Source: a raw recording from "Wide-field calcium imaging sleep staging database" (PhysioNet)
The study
A collection of GCaMP recordings of 12 mice, made at 16.81 Hz and scored by the authors in 10 s epochs as wake, NREM sleep, REM sleep or artefact, so that cortical calcium activity can be related to sleep-wake state.

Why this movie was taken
It is one minute of one recording of mouse Ms1, one of many in the collection; all six 10 s epochs are scored awake. No stimulus or treatment is stated. It is a single-panel widefield view of the whole dorsal cortex, front apparently up. GCaMP reports calcium; the exact line is not given and single cells are not resolved. Mid-grey is baseline, white +1.1%, black -1.1%; outside the brain is black. One contrast is used throughout, set for this movie alone. The 504 frames cover 0 to 60 s, each the mean of 2 recorded frames (about 0.12 s per frame), enlarged 4-fold. Scale not recorded. The signal was processed by the authors, and the whole-brain mean appears to have been removed, so shared slow waves are hidden and regions can look opposed. The minute was not chosen for what it shows and may be uneventful.

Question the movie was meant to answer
How does calcium signal vary over the dorsal cortex in space and time during this minute, and does its pattern change?

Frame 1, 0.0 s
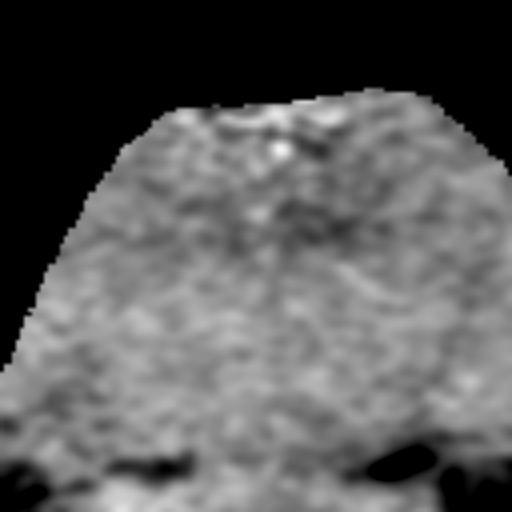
The dorsal cortex of an awake mouse is being filmed through the skull or a window: both hemispheres, with frontal and motor areas toward the nose, somatosensory areas behind and to the sides, and retrosplenial and visual areas at the back. When neurons fire, calcium enters through voltage-gated channels and synaptic receptors, and GCaMP brightens as it binds that calcium. Each point therefore sums many cell bodies, dendrites and axons, smoothed by the indicator's slow decay. Thalamic input, callosal links between matching areas, and neuromodulators such as acetylcholine and noradrenaline normally shape this activity; in waking mice, movement and arousal often recruit broad motor and sensory networks. The recording asks how those patterns shift during undisturbed wakefulness.

At this moment no region is strongly active. The frontal-to-central cortex near the midline sits modestly below baseline, more on one side, while parietal and posterior cortex is slightly above it. Because the whole-brain mean appears to have been removed, this means the medial band is less active than the rest, not necessarily inhibited. The small intense spot at the frontal midline and the sharp-edged deficits along the rear margin are probably vessels or tissue borders, where blood and motion distort fluorescence, rather than firing neurons.

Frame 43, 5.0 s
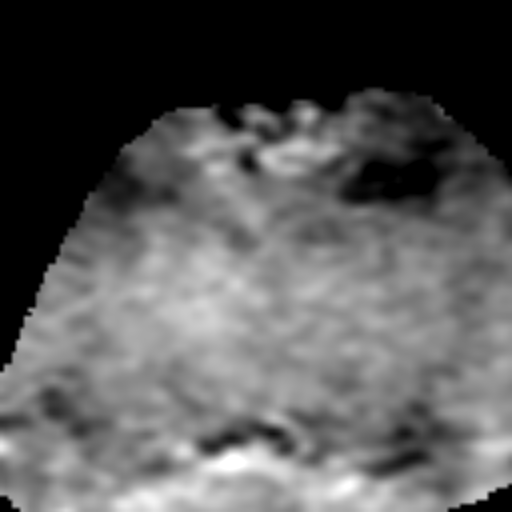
For about four seconds the cortex stays in quiet, weakly varying wakefulness: the medial dip wavers, and one frontolateral area rises to about +0.4% near 3.3 s and is back near baseline by 4.2 s. Then, in under a second, the pattern reorganises. Frontolateral cortex starts to fall in both hemispheres by about 4.5 s and drops sharply by 5.0 s, past the -1.1% limit on one side, while central sensorimotor cortex rises by about 0.3%, more in the other hemisphere.

The mouse probably moved. In other waking-mouse recordings, movement excites broad sensorimotor networks through motor commands, sensory feedback and arousal, which could explain the modest central rise. The frontal drop is harder to read as neurons falling silent. The rear band brightens gradually from about 4.0 s, alongside the early frontal fall, and at 5.0 s the rear-margin deficits give way and a dark midline arc appears with the deepest frontal loss. Similar combinations of frontal deficit, bright rear band and midline arc occur in two other recordings of this mouse, with fine frontal detail in nearly the same place. Brain displacement or blood at fixed structures therefore probably contributes. The near-bilateral pattern leaves real frontal suppression possible; whether it outlasts the edge changes will help decide.

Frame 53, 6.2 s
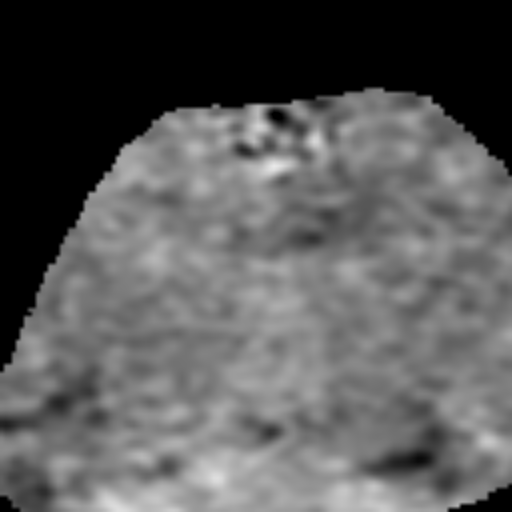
The cortex settles back toward quiet wakefulness within little more than a second. Frontolateral cortex recovers in both hemispheres, but at different rates: the milder side has halved its deficit by 5.5 s, while the deeper side goes from about -0.75% to only -0.55% by then, reaches half by 5.7 s and nears baseline at 6.2 s. The modest central sensorimotor rise fades over the same period, so the two probably belong to one brief event.

The sharp midline arc at the rear largely disappears within 0.2 s, as expected if the brain shifted and settled. The frontal deficit outlasts the arc, which could mean a transient drop in firing followed by renewed calcium entry, or a slower blood-related change. However, the rear deficits stay shallow and the rear band stays bright until about 6.2 s, so the frontal deficit does not outlast every edge change and a lingering artefact remains possible.

A compact deficit beside the frontal midline, on one side, stands out as the larger one shrinks and is weakening by 6.2 s. It could be local medial motor cortex lagging in recovery, or a vessel.

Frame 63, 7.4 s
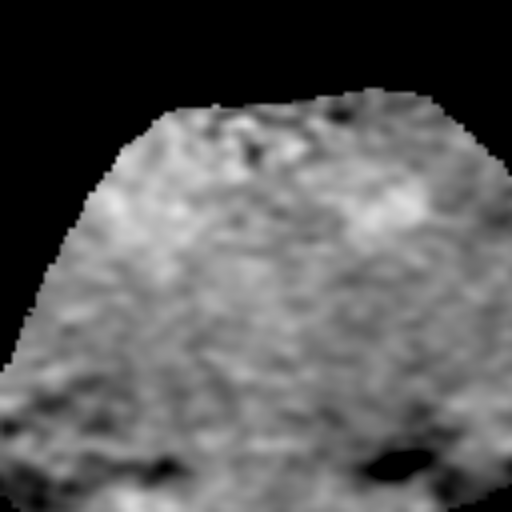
Frontolateral cortex swings from recovery to mild activation, rising above baseline in both hemispheres, which suggests frontal motor areas are firing more than the rest of the cortex. The hemisphere opposite the compact medial deficit leads, with a lateral patch by 6.6 s that broadens. It reaches about +0.5% at 7.4 s; the other side shows only a hint at 6.6 s and forms a clear patch of about +0.3% by 7.4 s. Callosal signals cross in tens of milliseconds, so this stagger probably reflects stronger or earlier drive on one side, or slower recovery on the other, rather than conduction time.

The compact medial deficit persists to 6.6 s, then breaks up and is nearly gone by 7.4 s. Late recovery of local motor cortex and a changing vessel signal would both look like this.

The rear-margin deficits return by 6.4 s and then stay, so the brain has probably resettled. The leading frontal area crosses above baseline at that same moment, so the start of its rise may owe something to resettling. It doubles over the next second while the margin holds steady, which is more likely neural: perhaps rebound from the drop, or renewed movement preparation. A slow blood-volume change could still contribute.

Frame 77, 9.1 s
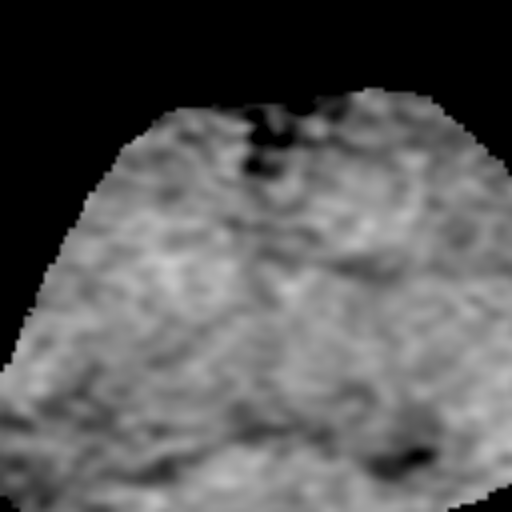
The frontal activation subsides over about a second and a half, and the cortex returns to weak, patchy wakefulness. Both frontolateral patches still stand out at 7.6 s and soften by 8.0 s. One is nearly at baseline by 8.3 s, while the hemisphere that led keeps about half its rise then and reaches baseline near 9.1 s, so calcium is probably being cleared after a short burst of extra frontal firing. What remains is faint: the leading hemisphere has a mild rise behind and medial to its earlier patch, perhaps sensorimotor cortex, while the other keeps a weak frontal one. The sensorimotor rise was already present during the frontal patch, so it outlasts the frontal activity rather than receiving it.

A strong deficit opens at the frontal midline from about 7.6 s and keeps changing shape. A thin line trails back from it along the midline at 8.5 to 8.8 s, which suggests the sagittal sinus or its tributaries, with blood or small movements altering the light. One rear-margin deficit shrinks from 8.5 s, consistent with slight movement.

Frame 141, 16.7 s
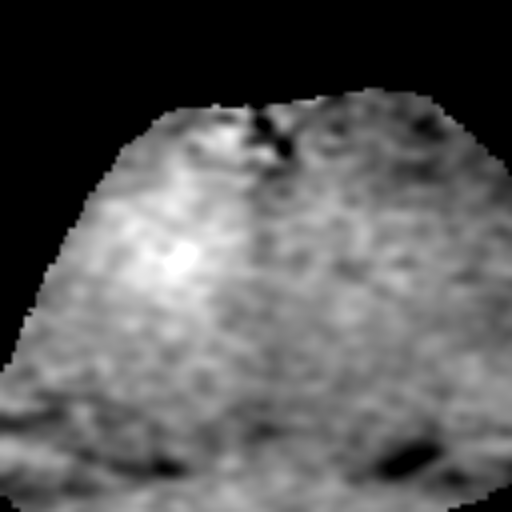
One hemisphere's sensorimotor cortex becomes strongly active, the clearest probably neural event so far. Weak events lead up to it: posterior-lateral cortex opposite rises slightly near 10 s, and frontolateral cortex rises on both sides from 12.4 to 13.1 s. The future burst hemisphere then brightens alone from 14.2 to 15 s, and both anterior areas rise again faintly at 15.4 s and from 16.0 to 16.5 s. The burst itself takes only about 0.3 s: sensorimotor cortex climbs from about +0.3 to +0.7% by 16.7 s, its core exceeding +1.1%.

The strong zone fades gradually outward and backward but stops at the midline, as expected if neurons in one hemisphere are driven together; a shared vessel or whole-brain shift would not readily do this. Matching central cortex opposite rises at the same time, but only to about +0.2%. A movement or touch of the opposite limb is a plausible cause, since forelimb motor and sensory areas lie about here.

The opposite frontolateral cortex swings from about +0.3 to -0.2% as the burst begins. Removing the burst's own share of the mean could lower other areas by only about 0.1%, so callosal inhibition, shared changes hidden by mean removal, or blood and motion must account for most of it. The rear midline darkens slightly, consistent with a small body movement. Frontal-midline flicker continues throughout, strengthening the vessel reading.

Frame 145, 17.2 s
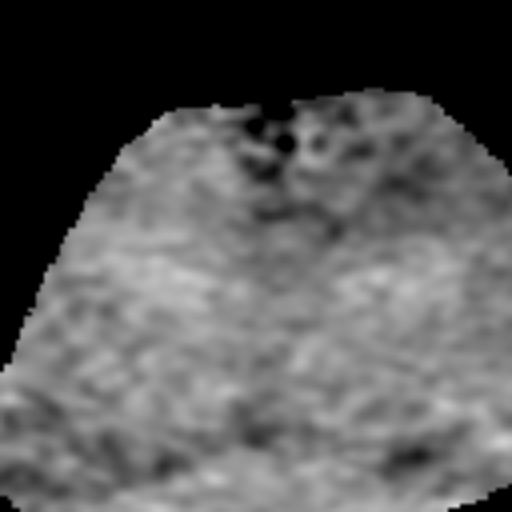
The one-sided sensorimotor burst collapses to less than half its size within about half a second, leaving a weak remainder. Its core is still strong at 16.8 s, patchy and weaker by 16.9 s, and about half its peak by 17.1 s, with roughly +0.3% left at 17.2 s. Firing there has probably dropped sharply, letting pumps and exchangers clear calcium and GCaMP dim. Blood-volume responses usually take a second or more to subside, so this quick fall supports a neural burst.

A weaker, two-sided pattern is now visible: the matching central cortex opposite, which rose with the burst, peaks at about +0.25% at 16.9 s and then declines too, so by 17.2 s the two sides look more alike. The opposite side therefore does not join afterwards; it was recruited weakly at the same time and becomes easier to see as the burst fades. Near-simultaneous thalamic or callosal drive, or shared sensory feedback from a movement, could cause this.

The opposite frontolateral dip deepens to about -0.3% and outlasts the burst, which makes mean removal, or direct callosal inhibition by the burst, less likely as its sole cause. A beaded line along the midline at 16.9 s again fits the sagittal sinus.

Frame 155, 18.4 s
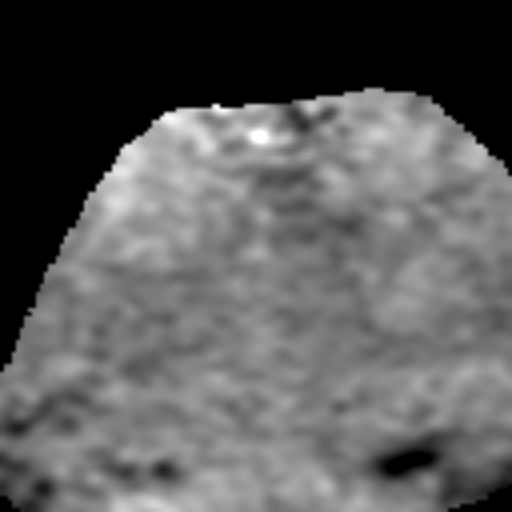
The cortex moves out of the after-phase of the burst, and activity balance shifts from central sensorimotor to frontal areas. The two matching central patches persist to about 17.5 s, weaken by 17.8 s and are mostly gone by 18.1 s, leaving only a faint trace in the hemisphere that did not burst. This similar decline fits shared drive, such as sensory feedback from a movement, fading on both sides.

The frontal dip in that hemisphere lasts longer, forming a band toward the midline until 18.1 s, then largely lifts by 18.4 s. Outlasting the burst by about a second, it was probably a period of reduced frontal firing, with GCaMP brightening as firing resumed. Frontal cortex is now slightly above baseline on both sides, as after the earlier drop near 5 s, so rebound is possible. However, the rise on the burst side hugs the brain edge, and a rear-margin deficit deepens meanwhile, so slight movement or blood changes may contribute.

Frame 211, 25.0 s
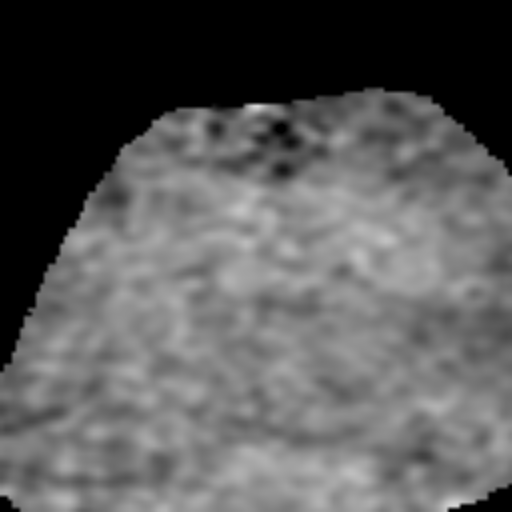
Frontal cortex produces some of its strongest activity of the minute so far, in repeated swings rather than one burst. Both hemispheres peak together near 18.9 s, at about +0.7% in the earlier burst hemisphere and +0.4% opposite, while central cortex lies lower, as expected if callosal or thalamic input drives paired motor areas together. By 20.0 to 20.6 s the frontal margin dims and the rise sits farther back, over central cortex on both sides. The burst hemisphere then dominates, with a broad frontolateral rise of about +0.7% from 21.7 to 22.4 s that is less than half that size by 22.9 s and returns, farther forward, at 24.0 s. These could be small movements or shifts in motor readiness, but no behaviour is shown.

By 24.7 to 25.0 s the frontal margin has dropped and central cortex is about +0.2% on both sides, so the frontal-then-central order repeats; the final state is also a weaker version of the 5 s pattern. As then, the rear-margin deficits shrink strongly; they also weakened during the 20.6 s dimming and deepened with the rises at 18.9 and 22 s. This repeated pairing makes brain movement or blood a stronger candidate for part of the frontal swings, so my earlier rebound explanation is less secure, although arousal could drive both.

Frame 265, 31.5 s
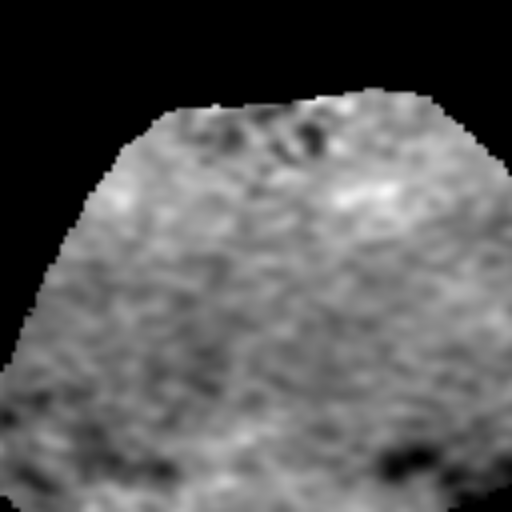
The cortex moves through a series of brief, differently placed activity patterns, ending in a two-sided frontal rise. After the frontal drop lifts by 26.1 s, posterior-lateral cortex rises first in the burst hemisphere, near 26.6 s, and then in both until about 28 s, suggesting sensory or arousal drive to parietal areas. From 27.5 s the same hemisphere also has a frontal patch, and by 28.6 s a band of opposite frontal cortex dips. The patch is gone by 29.3 s but the dip remains, so mean removal or inhibition from the patch alone does not easily explain it. Both sides are nearly level by 30.4 s.

Within the next second, frontal cortex rises on both sides, most strongly in a compact patch in the hemisphere that had dipped, while central cortex lies lower. Shared motor drive is plausible, perhaps with rebound. The rear-margin deficits vanish briefly near 29.3 s, during the one-sided frontal dip, so displacement or blood may deepen that dip. They are back by 30.0 s, about a second before the new frontal rise, and were also deep at 27.2 s without a strong frontal rise. The rise therefore does not simply follow the margin.

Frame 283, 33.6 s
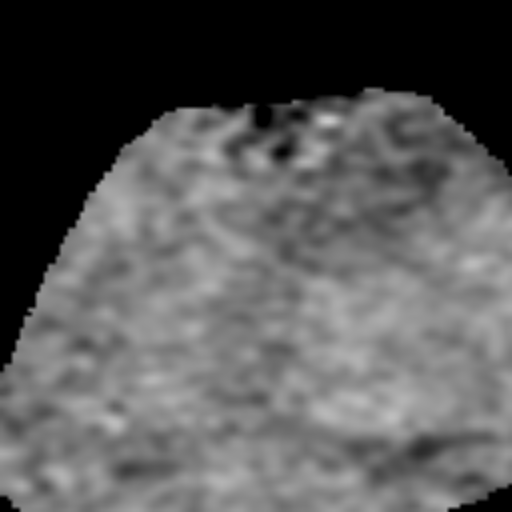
The two-sided frontal activation spreads, draws in toward the midline and then fades, and the side that led falls below baseline. By 31.8 to 32.2 s the compact patch has broadened across frontal cortex toward the midline, with a weaker rise opposite. Shared motor or arousal drive probably recruited neighbouring frontal neurons; central cortex is slightly lower on both sides at first, which mean removal may deepen. From 32.6 to 32.9 s frontolateral cortex falls back to near baseline, but medial frontal cortex on both sides stays at about +0.2 to +0.4%, so activity contracts to medial motor areas. Posterior-lateral cortex of the other hemisphere rises briefly at about the same time. The rear-margin deficits persist meanwhile, so this decay does not simply follow the margin and is probably falling neural calcium.

At 33.3 s medial frontal cortex brightens again for a moment, mainly in the other hemisphere. A beaded midline appears with it, suggesting that movement or sinus blood contributes. By 33.6 s the formerly leading frontal cortex is modestly depressed, and central-to-posterior cortex on that side is slightly higher. Reduced firing after the activation is possible, but the rear deficits shrink at the same time, as in earlier frontal drops, so displacement or blood remains a rival explanation.

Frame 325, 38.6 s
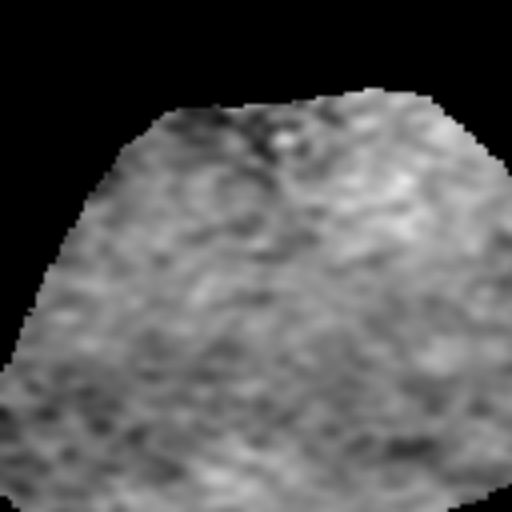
Frontal activity passes from a weak two-sided pattern to a clear rise in one hemisphere, the same one that led at 31.5 s and dipped at 33.6 s. At 34.5 s both frontolateral areas rise while a medial band lies lower, suggesting shared drive. This nearly levels by 35.3 s, and weak rises remain along one lateral edge until 36.1 s. By 38.6 s, frontal-to-anterior sensorimotor cortex brightens broadly on the leading side, mostly within the last 0.8 s and fading before the midline. Its neurons have probably been recruited together, perhaps for a movement or preparation of one, although none is visible.

The opposite frontal margin is already low at 37.0 s, so neither inhibition from this rise nor mean removal caused by it explains how that dip began. Rear deficits persist through the dip and do not clearly deepen with the rise, which weakens the earlier link between frontal swings and displacement. Posterior cortex opposite the rise is patchily low, so some movement or blood contribution remains possible.

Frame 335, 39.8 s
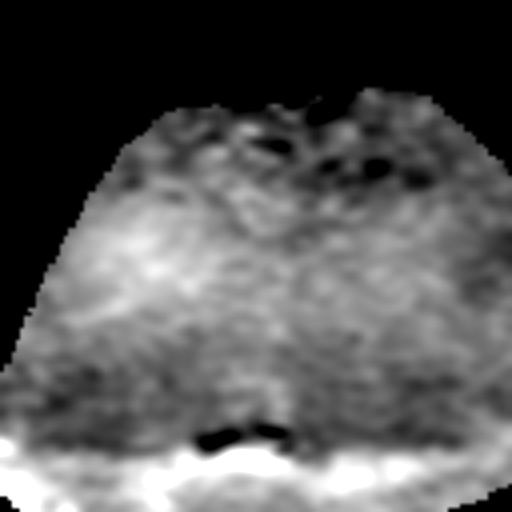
Activity switches hemispheres, and sensorimotor cortex opposite the earlier frontal rise is active in two pulses. The frontal-to-anterior sensorimotor rise holds to 38.9 s and is largely gone by 39.0 s, so that recruitment was brief. The opposite sensorimotor cortex begins to rise as it ends and has a broad patch by 39.2 s, at about +0.5%; it halves by 39.5 s, when faint central activity is seen on both sides, and surges again by 39.8 s.

The mouse probably moved, with motor commands and touch or limb feedback driving these neurons, perhaps once per movement. The first pulse precedes the largest edge changes, which favours a neural origin. The second coincides with an abrupt rear-margin band beyond +1.1%, a dark midline arc and scattered frontal deficits, repeating the 5 s pattern more strongly. Nearly the same arrangement, including the fine frontal spots, appears in another recording of this mouse, so fixed structures shifting or changing in blood content probably add to it. The frontal deficits appear within one frame of the edge changes, so they cannot be read simply as silenced neurons, though reduced firing may lie beneath. Posterior cortex was already low in the pulse hemisphere from about 38.6 s and falls on both sides at 39.8 s; mean removal against the bright band could account for some of that last step.

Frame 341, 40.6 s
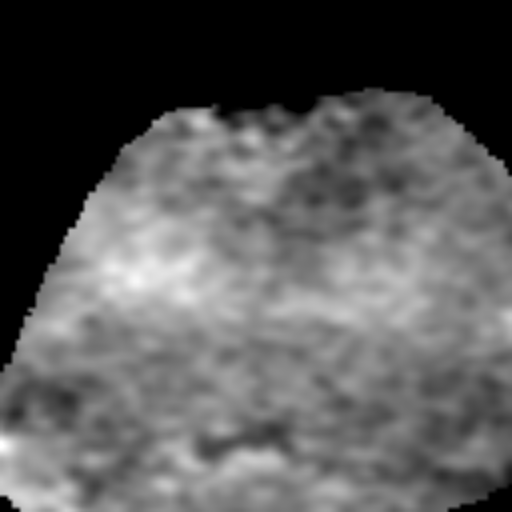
The second sensorimotor pulse strengthens, peaks and subsides, leaving weaker activity on both sides. Its core reaches the +1.1% limit at 40.0 to 40.1 s, then falls to about 60% of its peak by 40.4 s and lingers there as a smaller patch at 40.6 s, while matching central cortex opposite, at about +0.2% throughout, edges up to +0.3%. Limb feedback or callosal input could sustain this bilateral activity, as around the 16.7 s burst. The rear band weakens at 40.1 s while the pulse is at its peak, then rebounds at 40.2 s as the pulse falls; this mismatch favours neural calcium for much of the pulse.

Frontal cortex opposite the pulse, active at 38.6 s, sinks into a merged deficit, deepest at 40.1 to 40.2 s and faint by 40.6 s. Such a coherent loss could be callosally driven inhibition or reduced firing. However, its darkest part is sharp-edged, lies where the 5.0 s deficit was deepest, and recurs there in another recording of this mouse. The rear edge also fades by 40.6 s with it. Blood or brain displacement at a fixed structure therefore probably supplies much of the deficit.

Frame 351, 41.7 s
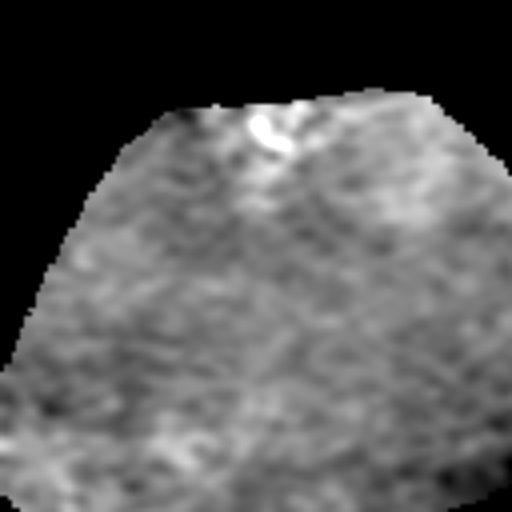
The movement-like episode winds down, and activity shifts from sensorimotor cortex to frontal cortex of the opposite hemisphere. The pulse's remnant fades gradually, still clear at 40.8 s and near baseline by 41.5 s, while the matching central rise opposite fades over a similar time. This fits waning shared drive or limb feedback, plus clearance of residual calcium.

The frontal deficit opposite the pulse retreats toward the midline by 40.9 s, where medial frontal cortex is low on both sides until about 41.5 s, perhaps through reduced firing in medial motor areas or blood beside the sinus. Lateral to it, frontolateral cortex starts rising at 41.2 to 41.4 s and forms a clear patch by 41.7 s, with no matching rise in the pulse hemisphere. This side led at 31.5 and 38.6 s, so rebound or renewed motor drive is plausible.

The dark rear midline arc is gone by 41.0 s, but the rear margin does not come to rest: the arc region turns bright and the band behind it dims steadily from 41.2 s, in step with the frontal rise. Displacement or blood may therefore contribute to that rise, although its one-sidedness favours a neural part. The intense frontal-midline spot, which changes shape throughout, is probably vascular.

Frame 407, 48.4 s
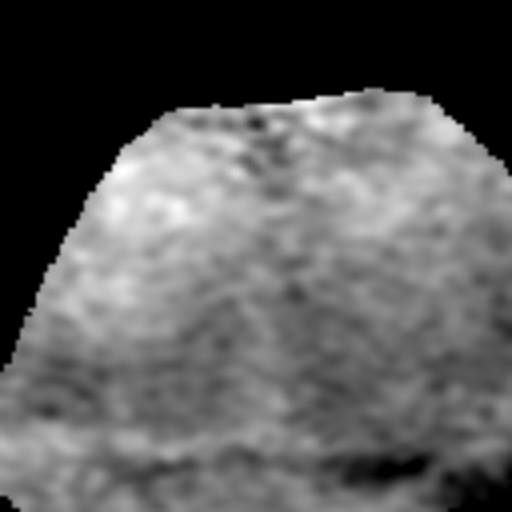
Anterior cortex is recruited on both sides in separate episodes, with weaker, local activity between them. The one-sided frontal rise becomes bilateral by 42.8 s, when its compact patch strengthens and the opposite hemisphere brightens broadly from frontal to sensorimotor cortex. By 43.2 to 43.5 s the frontal part has dimmed and central sensorimotor cortex is raised on both sides, more in the pulse hemisphere, before most of it fades by about 44 s. A paired frontal rise follows at 45.1 s, nearly as large as at 42.8 s, with low posterior-lateral cortex in the pulse hemisphere, then a small lateral sensorimotor patch in that hemisphere at 46.2 s. Near 47.4 s frontolateral cortex opposite rises faintly; by 47.8 s both sides are strongly active, and at 48.4 s the pulse hemisphere is stronger, so the side that starts is not the side that ends up dominant. Shared motor or arousal drive, with a changing side bias, could explain this.

Posterior cortex is lower in the two strong episodes, which may be real or a product of mean removal. The rear-margin deficits also deepen in both and are weaker between them, in keeping with a contribution from displacement or blood. The 45.1 s rise lacks deep deficits, however, and together with the changing lead it favours a neural component.

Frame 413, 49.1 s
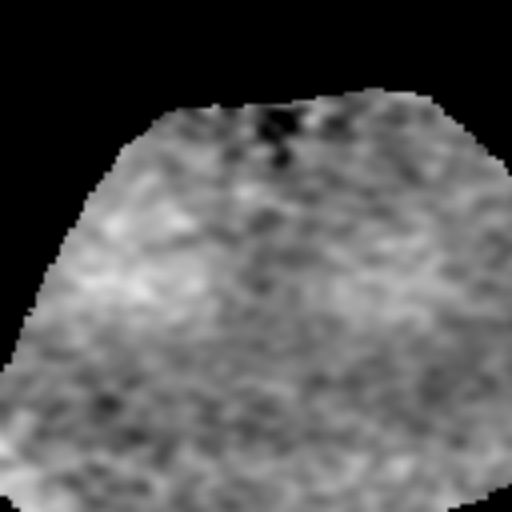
The two-sided activation moves backward within about 0.7 s, from frontal toward central sensorimotor cortex, and stays stronger in the pulse hemisphere. On that side sensorimotor cortex was already raised at 48.4 s, so the shift there is partly frontal activity decaying first. In the other hemisphere the rise does relocate: its frontal margin dims by 48.8 s, and by 49.0 to 49.1 s a weak patch sits in matching central cortex. Motor commands followed by limb feedback, shared across the callosum or driven on both sides, could produce this order, and the paired patches resemble the after-phases of the earlier bursts.

The rear-margin deficits shrink from 48.5 s and are largely gone by 48.9 s, as in earlier frontal dimmings, so displacement or blood may exaggerate the frontal loss. It does not readily explain two matching central patches. A bright spot beside the frontal midline at 48.8 to 48.9 s vanishes by 49.0 s and is probably vascular.

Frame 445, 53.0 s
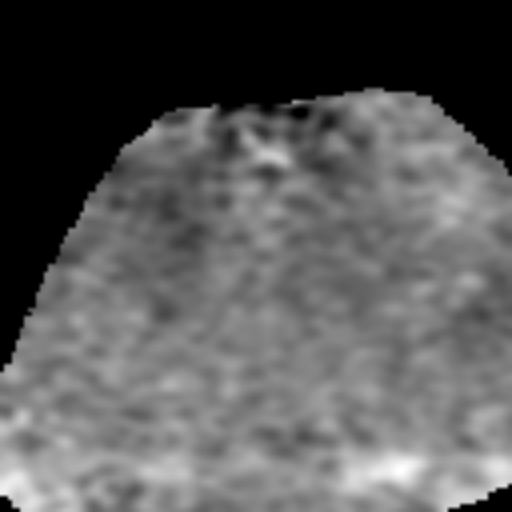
The cortex leaves the paired sensorimotor after-phase and swings weakly between frontal and central patterns, without another strong burst. The matching central patches have largely faded by 49.7 s, while medial frontal cortex lies low on both sides. By 50.5 to 51.1 s the balance reverses: frontal areas are mildly raised, and central cortex is low on either side of a brighter midline. These dips partly overlap the earlier active patches, so they may be reduced firing after activation or, at this 1 to 2 s delay, incompletely corrected light absorption by arriving blood. The bright midline again suggests the sinus.

This nearly levels by 51.7 s. At 52.4 s frontal cortex falls on both sides; by 53.0 s the dip extends back into sensorimotor cortex in the hemisphere that led at 48.4 s, while the opposite frontolateral cortex has recovered to slightly above baseline. The rear margin brightens during both frontal lows, so displacement or blood probably contributes, but the late split between hemispheres suggests a separate, possibly neural, component.

